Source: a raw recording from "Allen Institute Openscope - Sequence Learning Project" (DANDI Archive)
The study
Head-fixed mice on a running wheel passively watch three 2 s natural movie clips (A, B, C; greyscale footage of mice and their surroundings) while two-photon imaging covers four visual cortical areas at two depths each. It asks whether cortical neurons come to predict a learned sequence, and whether this is common to several areas.

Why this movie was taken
It is one excerpt of many, not chosen for what it shows. Mouse 687158 (female, 131 days, Cux2-CreERT2;Camk2a-tTA;Ai93) expresses GCaMP6f in upper-layer excitatory neurons, which brightens when a cell fires. Primary visual cortex, 266 µm deep, 59 min into a training session: clips and grey screen in random order, after 500 A-B-C repeats; two earlier A-B-C training sessions. Left: fluorescence, fixed contrast. Right: dF/F against each pixel's median in this clip, black 0% to white +46%; flickering speckle is noise. 142 frames, 0 to 59.32 s, about 0.42 s apart, each averaging 4 raw frames, so fast events are blurred; smoothed, shrunk, motion-corrected by the authors. 1.19 µm per pixel. Stimuli change every 2 s: grey until 4.8 s, then A 4.8, B 6.8, B 8.8, grey 10.8, C 12.8 s and so on. Recorded running speed is 0 throughout.

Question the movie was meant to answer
Which cells, if any, change in fluorescence, when, and is there any relation to the clips or grey screen?

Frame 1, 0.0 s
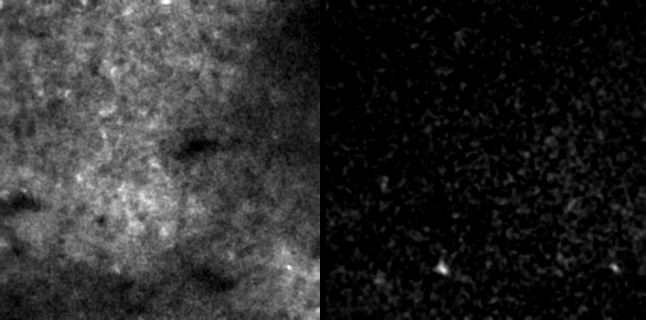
This is a sheet of primary visual cortex near the lower border of layer 2/3, where Cux2-lineage pyramidal neurons combine visual input relayed through layer 4 with local recurrent and feedback signals. The driver labels excitatory cells of layers 2/3 and 4 (PMC5604087), so at this depth some upper layer 4 cells may be included. Spikes open voltage-gated calcium channels, and GCaMP6f binds the incoming calcium and brightens, then dims over several hundred milliseconds as calcium is cleared. Fluorescence therefore reports recent firing, indirectly. The diffuse, textured glow is mostly neuropil, the mesh of labelled dendrites and axons, with few cell bodies standing out. The dark elongated gaps are probably blood vessels or their shadows, which carry no indicator.

Firing here is usually sparse, with each neuron favouring particular visual features. The experiment asks whether hundreds of A-B-C repeats have taught these cells to anticipate the next clip. Random order helps separate responses to a clip from responses to its learned position.

At this moment the screen is grey and the mouse is still, and the network is mostly quiet. One compact, roughly soma-sized source is clearly above its median, along with a smaller one near the bright neuropil and a faint third. With no clip showing, these are probably spontaneous firing or decay from earlier spikes; a single frame cannot separate the two, or tell a soma from a dendrite.

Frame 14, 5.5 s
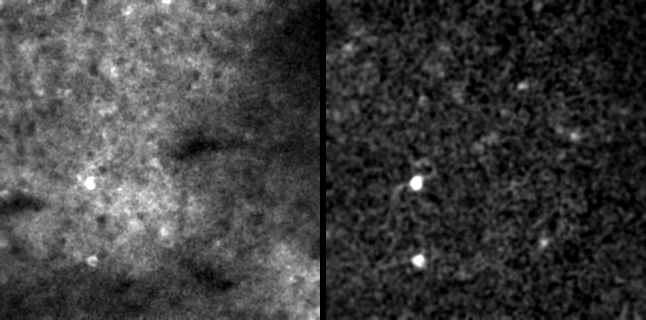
Two neurons fire strongly soon after clip A replaces the grey screen, one slightly before the other. Both were near baseline at 4.6 s, just before the 4.8 s onset. The lower cell is already well raised at 5.0 s and the upper one only at 5.5 s, when both stand about 55% above their medians. The upper cell also lights thin, curved processes joined to its compact body. These are probably proximal dendrites, where back-propagating spikes open calcium channels, which supports a real neuron firing, likely a burst. A few other small sources rise weakly.

These cells probably receive input matching a feature of clip A, or respond to the sudden appearance of contrast after grey. One presentation cannot separate these from chance firing or a learned expectation; later A clips can test it.

During the preceding grey, only brief, weak, scattered sources appeared. The sources bright at 0 s had faded by 0.8 s, fitting GCaMP6f decay after brief firing, and they lie apart from the two cells active now. The field-wide glow rises too, clearly higher than its swings under grey at 1.7 and 3.8 s. A neuropil response to A is therefore possible, but one onset cannot establish it.

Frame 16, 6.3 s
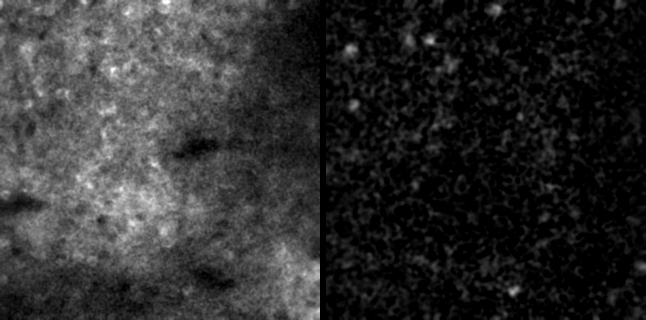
Clip A is still playing, but activity has moved to other neurons. Both cells that fired after its onset fell back toward baseline. The upper one, with its dendrites, was much reduced by 5.9 s, while the lower one was still clearly raised then and lost by 6.3 s. This fits calcium clearance after brief bursts that were not sustained through the clip. The lower cell had also started earlier, so it probably fired for longer.

Meanwhile two other neurons peaked at 5.9 s. One, weakly raised at 5.5 s, is still dimly active; the other has faded. Several weaker sources have now risen, mostly in the same part of the field as those two. This relay could reflect cells tuned to successive features of the clip, or ordinary sparse, unrelated firing; repeats of A could show whether the order recurs.

The diffuse neuropil signal also dropped field-wide at 6.3 s, but similar swings occurred under grey, so it cannot be read as suppression by A.

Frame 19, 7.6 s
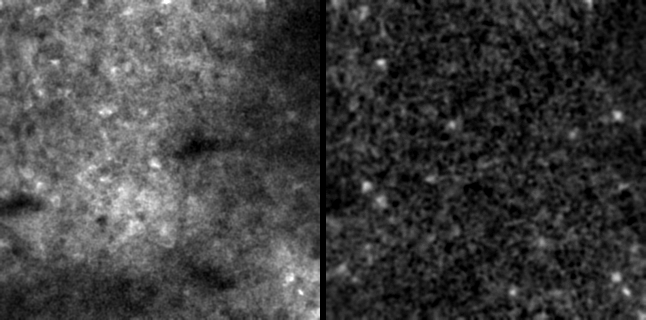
Different neurons become active around the switch from clip A to B, and then others once B is under way. By 6.7 s four sources stand out. The strongest, low in the field, was already weakly raised at 6.3 s, so its firing probably began late in A. It stays bright at 7.2 s and is faint by 7.6 s, fitting calcium clearance after a burst. The other three cannot be assigned to A or B, because that averaged frame lies too close to the 6.8 s switch. Two at the right fade quickly, while the upper-left one remains raised through 7.6 s, suggesting longer or repeated firing.

A new neuron at the left lights at 7.2 s, more clearly within B. By 7.6 s it is dimming as a close neighbour and a pair in the bright neuropil near the lower right rise. These are candidates for B-driven cells, and the second B, at 8.8 s, will be the first test. The weak field-wide rise at 7.6 s resembles the swings under grey.

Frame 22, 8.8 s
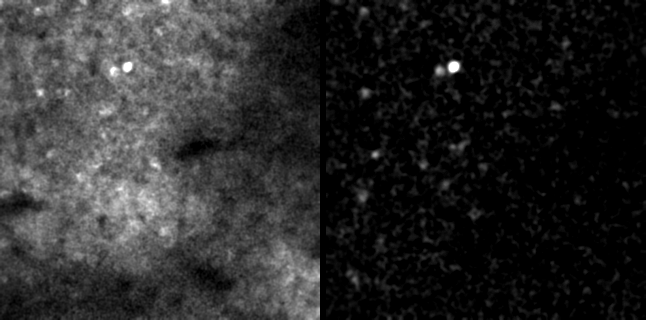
Two neighbouring neurons, their centres about 13 µm apart, fire strongly late in clip B, giving the strongest paired response since the two cells after A's onset. Both sit near baseline at 7.6 s and are far above it by 8.0 s, about 1.2 s into B, so they probably respond to a later feature of the clip, not its onset. They then part ways: by 8.8 s the left one has dimmed sharply while its partner stays bright, so the partner probably fired longer or again. Separate decays argue against one signal spilling across both. Nearby cells may share local input, but chance co-firing is possible.

The recruitment is wider than the pair. An upper-left cell climbs from 7.6 s and by 8.4 s is as bright as they are, several weaker neurons on the left side rise at 8.0 to 8.4 s and then fade, and another fires only at 8.4 s. The earlier B candidates have largely faded. Part of the dimming at 8.8 s is a field-wide drop like earlier ones. The second B is just starting, so this frame cannot test it; if these cells follow clip content, they should fire again near 10 s.

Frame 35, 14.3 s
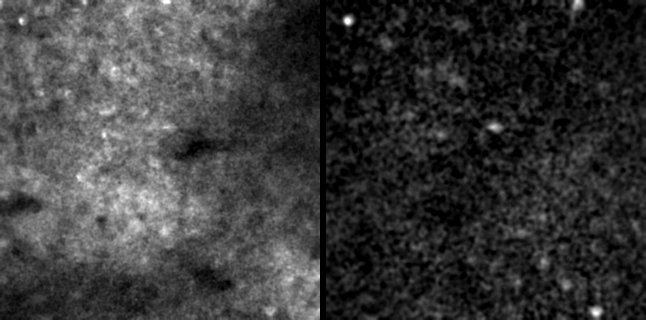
The second clip B re-excites some of the first B's late cells but not the bright pair. The pair's right partner only decays from the first B, steadily from 8.8 to 10.5 s, and the left one stays low throughout. By contrast, the upper-left cell that was strong at 8.4 s is strong again at 9.7 s. A left-side neuron that peaked at 8.4 s, late in the first B, is near baseline at 9.7 s and strong at 10.5 s, late in the second. These two may prefer features of B, with variable timing or strength, though two presentations cannot exclude chance. A third left-side cell, bright at 9.3 to 9.7 s, joins only in the second B.

When grey returns at 10.8 s, field-wide fluorescence falls and stays low for most of the 2 s, fitting reduced neuropil drive. Different cells are active at 11.8 and 12.6 s, probably spontaneously or after B's offset; a weak lower-right one also stood out during the opening grey. One upper-left neuron, already raised under grey, strengthens by 13.5 s, after C's onset, and remains active at 14.3 s. C may have boosted it but did not start it. Two other sources stand out early in C and fade as others rise; one was weakly active in late B, so it is not exclusive to C.

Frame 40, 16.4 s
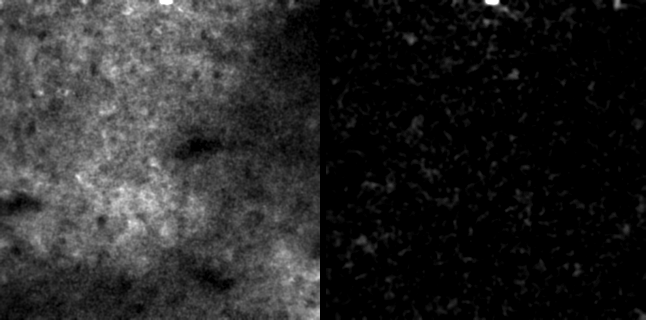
Clip A returns at 14.8 s, but the two neurons that fired after its first onset stay silent, so their link to A, or to contrast appearing after grey, is not confirmed. This A followed C, so the step in contrast was smaller. The upper-left neuron, active since before C, dims at 15.1 s, recovers at 15.6 s and is near baseline by 16.0 s. This probably reflects renewed firing before calcium cleared, and its persistence past C's end further weakens a C-specific reading. Two other sources peak at 14.7 s, late in C, and fade by 15.1 s. A neuron in the bright neuropil is faint at 15.1 s, peaks at 15.6 s and is lost by 16.0 s, a brief burst early in A.

A right-side cell that fired at 6.7 s, late in the first A, is raised again at 16.0 s, about 1.2 s into this one. It is the only hint of repetition, and its timing within the clip differs.

A source cut off by the upper edge rises at 16.0 s and stays very strong at 16.4 s, even as field-wide fluorescence falls. It is probably a firing neuron; the tissue is steady here, so movement is a less likely cause. The field-wide rise and fall still does not indicate excitation or suppression.

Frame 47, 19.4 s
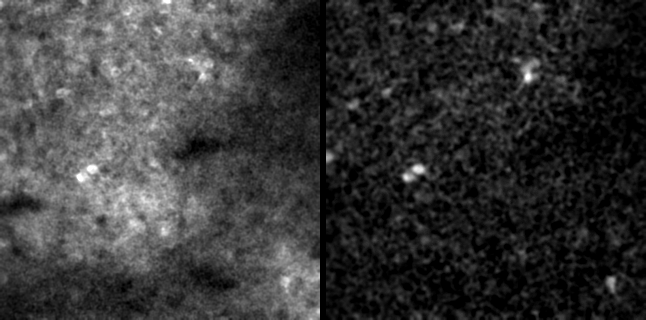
Firing is sparse through clip C, which begins at 16.8 s, then several neurons are recruited around the change to clip B at 18.8 s. The upper-edge source fades sharply by 16.8 s, fitting decay after a burst. One left-side neuron rises weakly at 17.2 s, peaks at 17.7 s and is lost by 18.5 s. It is the cell that fired late in both earlier B clips, so it is not exclusive to B.

At 18.9 s another left-side neuron fires very strongly. This averaged frame is too close to the switch to show which clip drove it. By 19.4 s it has dimmed in place while its immediate neighbour, about 13 µm away, brightens, so these are two cells firing in turn rather than one moving.

An upper-right neuron, faint at 18.9 s, now lights its body and curved proximal processes about 0.6 s into B, and a lower-right cell also rises. It lies far from the dendrite-bearing cell seen after A's onset and is a different neuron; a similar delay after a clip switch is all they share. The bright pair of the first B is silent so far. The field-wide glow had already risen by 18.5 s, so it did not begin with this switch.

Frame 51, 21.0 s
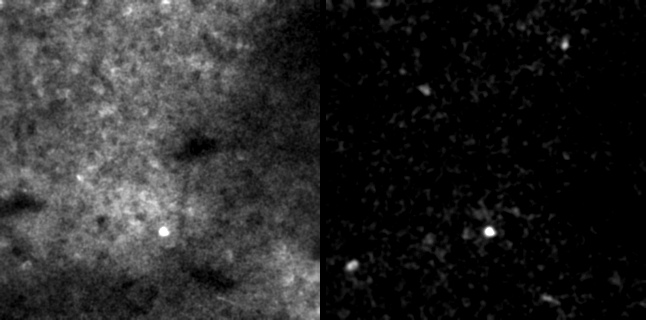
Clip B recruits a broad set of neurons about 1 s after its onset, then most fall silent and one dominates. At 19.8 s about a dozen cells scattered over the field stand out together, the widest recruitment so far. They include the right member of the left-side pair, which outlasts its partner, the lower-right cell, and one left-side cell that was bright at 9.3 to 9.7 s in an earlier B. Most have largely faded by 20.2 s, fitting calcium clearance after brief firing. The bright pair of the first B does not take part, so B recruits mostly different cells each time. One left-side neuron bright at 19.8 s dims as its close neighbour peaks at 20.2 s: again adjacent cells active in turn, perhaps through shared local input or by chance.

In the upper-right group, the brightest compact part changes between 19.4 and 19.8 s, so two cells may be active rather than one neuron with its dendrites.

The dominant neuron, weakly raised at 19.8 s, brightens at 20.6 s, late in B, and stays strong at 21.0 s, after C begins, probably through repeated spikes. It also stood out at 10.9 s, just as the second B ended, so it may follow the end of B. It persists through a sharp field-wide drop, so its signal is local.

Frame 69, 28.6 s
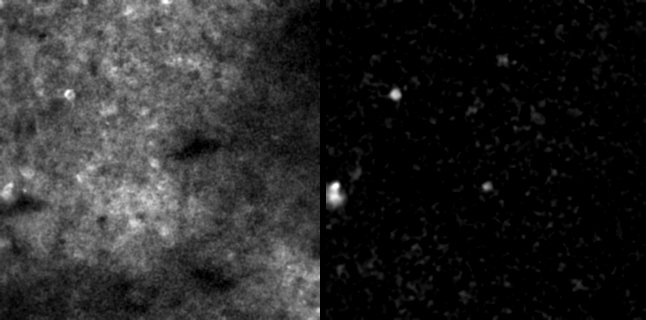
A neuron at the left edge fires the largest and longest event so far, and it does so under the grey screen. It is near baseline at 24.8 s, as clip A gives way to grey, is clearly raised by 25.2 s and near its peak by 25.7 s. Thin processes radiate from its body, one reaching roughly 100 µm. These are probably dendrites loaded with calcium by back-propagating spikes during a burst. They have faded by 27.3 s while the body stays bright, perhaps because its larger calcium load clears more slowly or firing continued. No clip was showing, so this is spontaneous activity or a response to losing the clip. By 28.6 s a compact source just above the body stands out, possibly a neighbour.

Earlier, the dominant neuron had largely faded by 22.3 s. A nearby cell fires at 21.5 s, about 0.7 s into C, and stays raised across the switch to A; it fired at the same stage of the first C, but not the second. A right-edge cell peaks at the switch to grey, having fired already at 22.7 and 24.0 s.

Under grey, the lower-right cell raised in both earlier grey stretches returns at 26.1 to 26.9 s; no clip has yet driven it. An upper-left neuron is active at 26.9 to 28.6 s, joined by three others at 27.8 s; its ring shape fits GCaMP6f excluded from a soma's nucleus.

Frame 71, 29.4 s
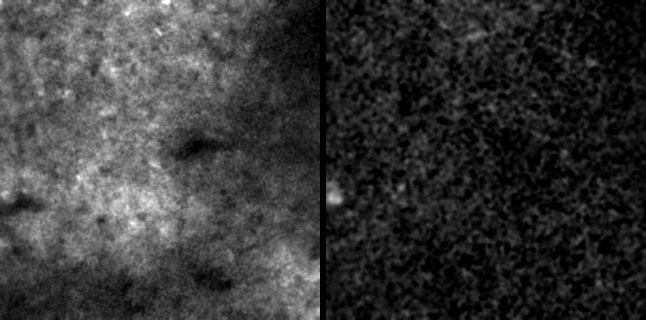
The active neurons fall quiet as clip A replaces the grey screen at 28.8 s, and no new cell clearly replaces them. The ring-shaped upper-left neuron drops sharply by 29.0 s and is lost by 29.4 s, as does a smaller source near the middle of the field. That speed fits GCaMP6f decay once firing stops, though a field-wide dip adds to the dimming at 29.0 s. The timing does not show that A silenced them; their firing may simply have ended.

The left-edge neuron fades more slowly and is still raised at 29.4 s, over 3 s after its peak. One brief burst would normally clear sooner, so it probably kept firing at a lower rate. The compact source just above it dims faster, which fits either a separate neighbour or a dendrite clearing calcium quickly.

Fluorescence rises across the whole field at 29.4 s, about 0.6 s into A, much as it did when A first followed grey. Visually driven neuropil is known in mouse V1 (PMC5519560), so this may be one, though similar but smaller swings under grey keep it uncertain. The two cells that fired after that first onset stay silent, so they are not simply signalling A or contrast after grey.

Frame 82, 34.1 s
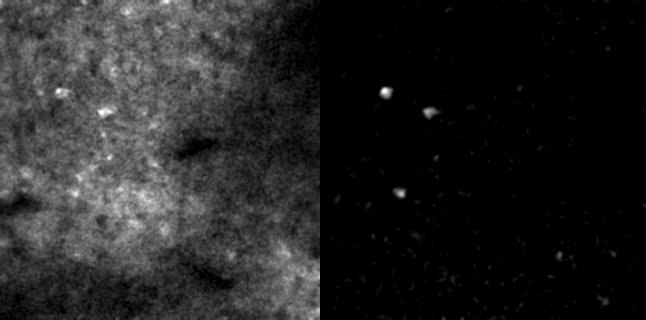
The network moves from near quiet to scattered firing late in the clip A that began at 30.8 s, then a different set of cells fires under grey from 32.8 s. At 32.0 s, about 1.2 s into A, many weak, soma-sized sources stand out, including a right-side cell also active late in two earlier A clips. Two near the upper edge remain bright at 32.4 s as most others drop out, and are near baseline by 33.2 s, fitting brief bursts followed by calcium clearance.

Two lower-right cells peak at 32.8 s, just at the switch. One was already raised at 32.4 s, so grey did not start its firing; it and a neighbour have faded by 34.1 s. By 33.2 s, with the screen grey, an upper-left neuron is very bright, its ring shape marking a soma. It peaks at 33.7 s with a neighbour and a third cell, as faint thin processes, probably dendrites, light near them; all three are dimming by 34.1 s. This strong firing cannot reflect current clip content, so it is spontaneous or follows A's offset. The lower-right cell seen in earlier grey periods is weakly raised again at 33.7 s.

The left-edge neuron returns close to baseline by about 32 s, ending its long decay.

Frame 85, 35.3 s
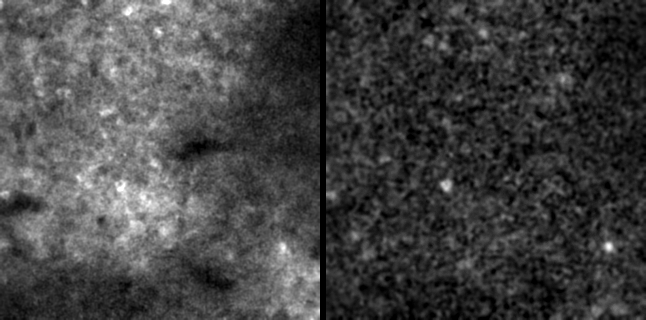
The three neurons that were active under grey stop firing before it ends, and two others become active after clip A begins at 34.8 s. The upper-left neuron, its neighbour and the third cell below all dim sharply by 34.5 s and are barely above background by 34.9 s. The decline began before the switch, so A did not end their firing; it fits calcium clearance.

By 35.3 s a neuron in the bright central neuropil and another in the lower right stand out locally. The lower-right cell is already faintly raised at 34.9 s, whereas the central one is not, so it probably fired later. The lower-right cell was also active at the same stage of the previous A, at 31.6 s, so it may prefer an early feature of that clip. It was silent in the A clips before that. Several weaker soma-sized sources, mostly near the upper edge, may also be active.

Fluorescence climbs across the whole field from 34.5 to 35.3 s, including dim regions, and inflates these cells' apparent responses. This is the third change from grey to A, and the field has brightened within about 0.7 s each time. That favours neuropil driven by contrast returning, though swings under grey mean it is not proved.

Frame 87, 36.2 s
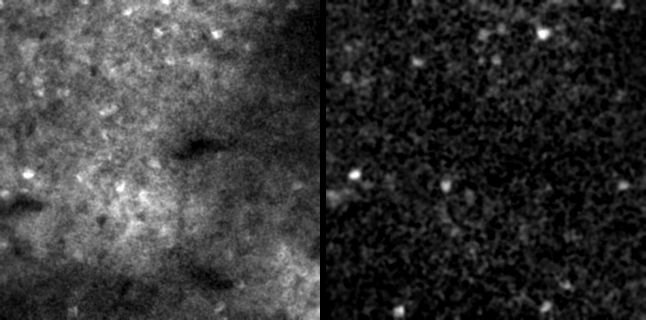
Several neurons scattered across the field fire almost together late in clip A, the broadest simultaneous recruitment of strong sources for some time. At 35.8 s the field is nearly quiet: the lower-right cell has dropped out, fitting calcium clearance after a brief burst, and only the central neuron stands out clearly. By 36.2 s, about 1.4 s after A's onset, one neuron near the upper edge and one at the left are very bright, and at least three others at the right and bottom have risen. They appear while field-wide fluorescence falls, so their signals are local. The steady vessels and central neuron argue against a large tissue shift.

The upper-edge neuron also fired late in the previous A, at 32.0 to 32.4 s, so a late feature of this clip is a plausible driver for it. Most of the others did not repeat clearly. The cells lie far apart, so a shared visual feature or a brief network-wide burst is more likely than purely local coupling, though chance remains possible. The delay argues against an onset response.

The central neuron stays active for about a second, probably through repeated spiking. The faint arcs below it may be dendrites, but they are barely above noise.

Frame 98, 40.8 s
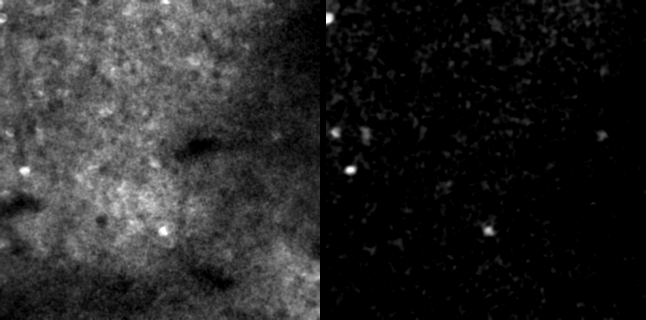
The group that fired together at 36.2 s breaks up, but two of its members are active together again in clip C. The upper-edge and central neurons are near baseline at 37.0 s, just after C begins at 36.8 s, while other cells are active. The central one is raised by 37.4 s and both are bright at 37.9 s, so each probably fired a second burst. Repeating under a different clip argues against a response specific to A; a feature common to both clips, shared input or chance could explain it. A neighbour about 27 µm from the central neuron, weakly raised at 37.9 s, peaks at 38.7 s, so it outlasts it.

Clip B follows at 38.8 s. At 39.1 s the upper-right cell that lit its processes early in the previous B is active again. A left-side neuron fires strongly from 39.5 s, about 0.7 s into B, peaks at 40.0 s and is still clearing calcium at 40.8 s. It lies about 8 µm from the left cell of 36.2 s, so is probably an adjoining neuron. An upper-left corner cell, already raised at 40.4 s, late in B, is brighter at 40.8 s. A lower-central neuron appears at 40.8 s, just as B ends. It is the cell that dominated around the end of the previous B, so firing near B's end is plausible, but the averaged frame spans the switch.

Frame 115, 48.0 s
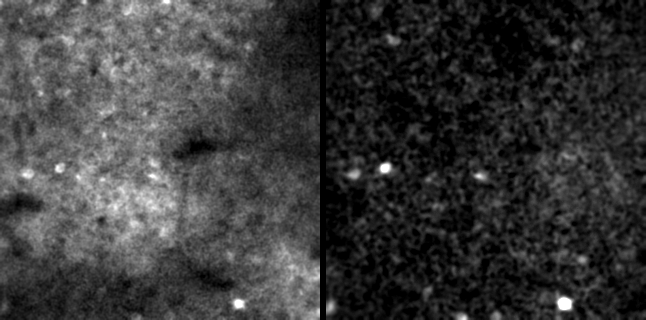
Activity passes through changing groups of neurons in clips C and A, almost stops under grey, then re-forms late in clip B. By 42.1 s, in C, the earlier cells have given way to a lower-right neuron, a lower-central group and a source at the lower-left edge. The lower-right neuron is still raised at 43.3 s, so its activity spans the switch to A at 42.8 s.

At 44.2 s, about 1.4 s into A, several neurons fire together, including a left-side cell rising to nearly 90% above its median. This is the same stage of A as the group of 36.2 s, but mostly different cells. Most have dimmed by 44.6 s, when a lower-central cell lost at 43.3 s is bright again, so it probably fired a second time.

Under grey from 44.8 s local firing almost vanishes, and fluorescence falls about 11% evenly across the field. The one clear cell, at 46.7 s, is the lower-right neuron also seen in earlier grey periods and never during a clip at comparable strength, apart from decay just after grey.

Clip B begins at 46.8 s. A bottom neuron is already intense at 47.5 s, and by 48.0 s one at the left is very bright, with two or three weaker ones. One of these matches the left cell of 36.2 s, not the adjoining cell of 40.0 s. The strong sources exceed the field-wide rise.

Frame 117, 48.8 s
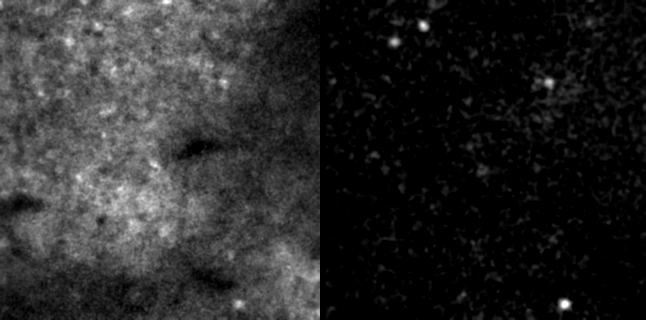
Firing shifts from the left side to the upper field late in clip B, while the bottom neuron spans both phases. The two left-side cells and the weaker one near the central neuropil drop to faint levels by 48.4 s, fitting brief bursts that ended as calcium was cleared. The bottom neuron stays strong through 48.4 s and is dimmer but still clearly raised at 48.8 s, so it probably fired longer or again.

An upper-left neuron, weakly raised at 48.0 s, becomes the strongest new source at 48.4 s, then dims as a nearby cell, faint at 48.4 s, brightens. Another neuron toward the right side lights at 48.4 s and persists. All three were rising before B gave way to A at 48.8 s, so A did not start them. They stand out at 48.8 s despite a sharp field-wide drop, so their signals are local, though the drop may hide weaker activity.

This turnover fits cells following successive features of B. Broad late recruitment also marked earlier B clips at 8.4 and 19.8 s. The strong cells now are mostly different from those, however, and the bottom neuron was silent in all four earlier Bs, so spontaneous firing or changing response strength remains possible.

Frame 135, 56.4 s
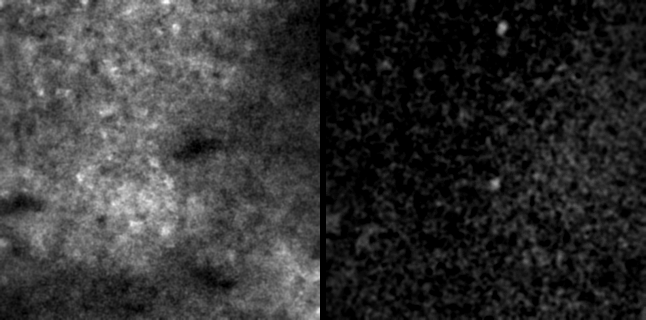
A group of neurons fires again at the same stage of the next clip B, good evidence of clip-linked firing in this stretch. During clip A the bottom neuron brightens a second time at 49.6 s, beside a very bright upper-left cell, and is near baseline by 50.9 s. B begins at 50.8 s; the bottom neuron rises by 51.3 s and is intense by 51.8 s. At 52.2 s several others join it, including the right member of the pair that fired late in the first B and the left-side cell of the B at 40.0 s. A thin process, probably a dendrite, links the pair member to a source above it. At 52.6 s the upper of the two upper-left cells and the right-side cell, both active as the previous B ended, are bright again. Shared input from late features of B best explains these recurrences, although each B recruits only part of the set.

With grey from 52.8 s almost all are near baseline by 53.9 s. A lower-right neuron fires then and is weakly raised at 55.1 s. It is the cell active at 46.7 s and in most earlier grey periods, so it probably prefers the grey screen or the loss of contrast. Late in grey one upper-edge and one central neuron stand out. The diffuse rise, strongest on the right, occurs without a clip, so it could be spontaneous neuropil activity or a slow brightness shift.

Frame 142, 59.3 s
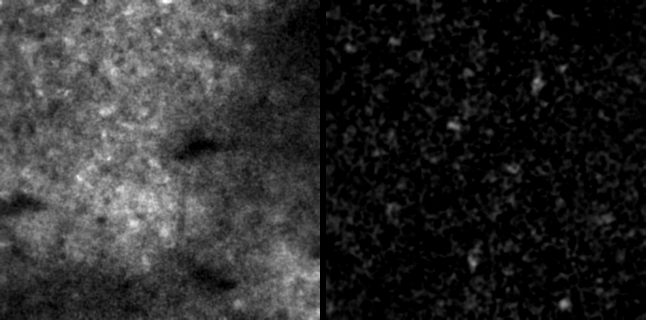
Neurons scattered across the field fire together late in clip B, which began at 56.8 s, the broadest recruitment of the excerpt. Almost all are quiet at 57.2 s. The bottom neuron leads at 57.6 s, and by 58.1 s, about 1.3 s into B, cells at the bottom, left, upper left and upper right stand far above baseline. Field-wide fluorescence rises too, but these local peaks exceed it. By 58.5 s the upper-left cell has strengthened, while some left-edge cells have faded and one new left-side neuron, also active late in the first two Bs, has risen. Most then dim sharply by 58.9 s, partly with a field-wide drop; the bottom neuron outlasts them and is only weakly raised at 59.3 s, fitting calcium clearance.

The bottom cell followed by the same strengthening upper-left cell repeats the order of 47.5 to 48.4 s at the same stage of B. The left cell active at 40.0 and 52.2 s in other Bs takes part more weakly. Late features of B are therefore a likely driver, with each cell taking part on only some presentations; a slow change in excitability could also explain why the bottom neuron joins only the last three Bs. Nothing here demonstrates prediction. The diffuse rise at 56.4 s, under grey, had faded by 57.2 s, so it was transient.

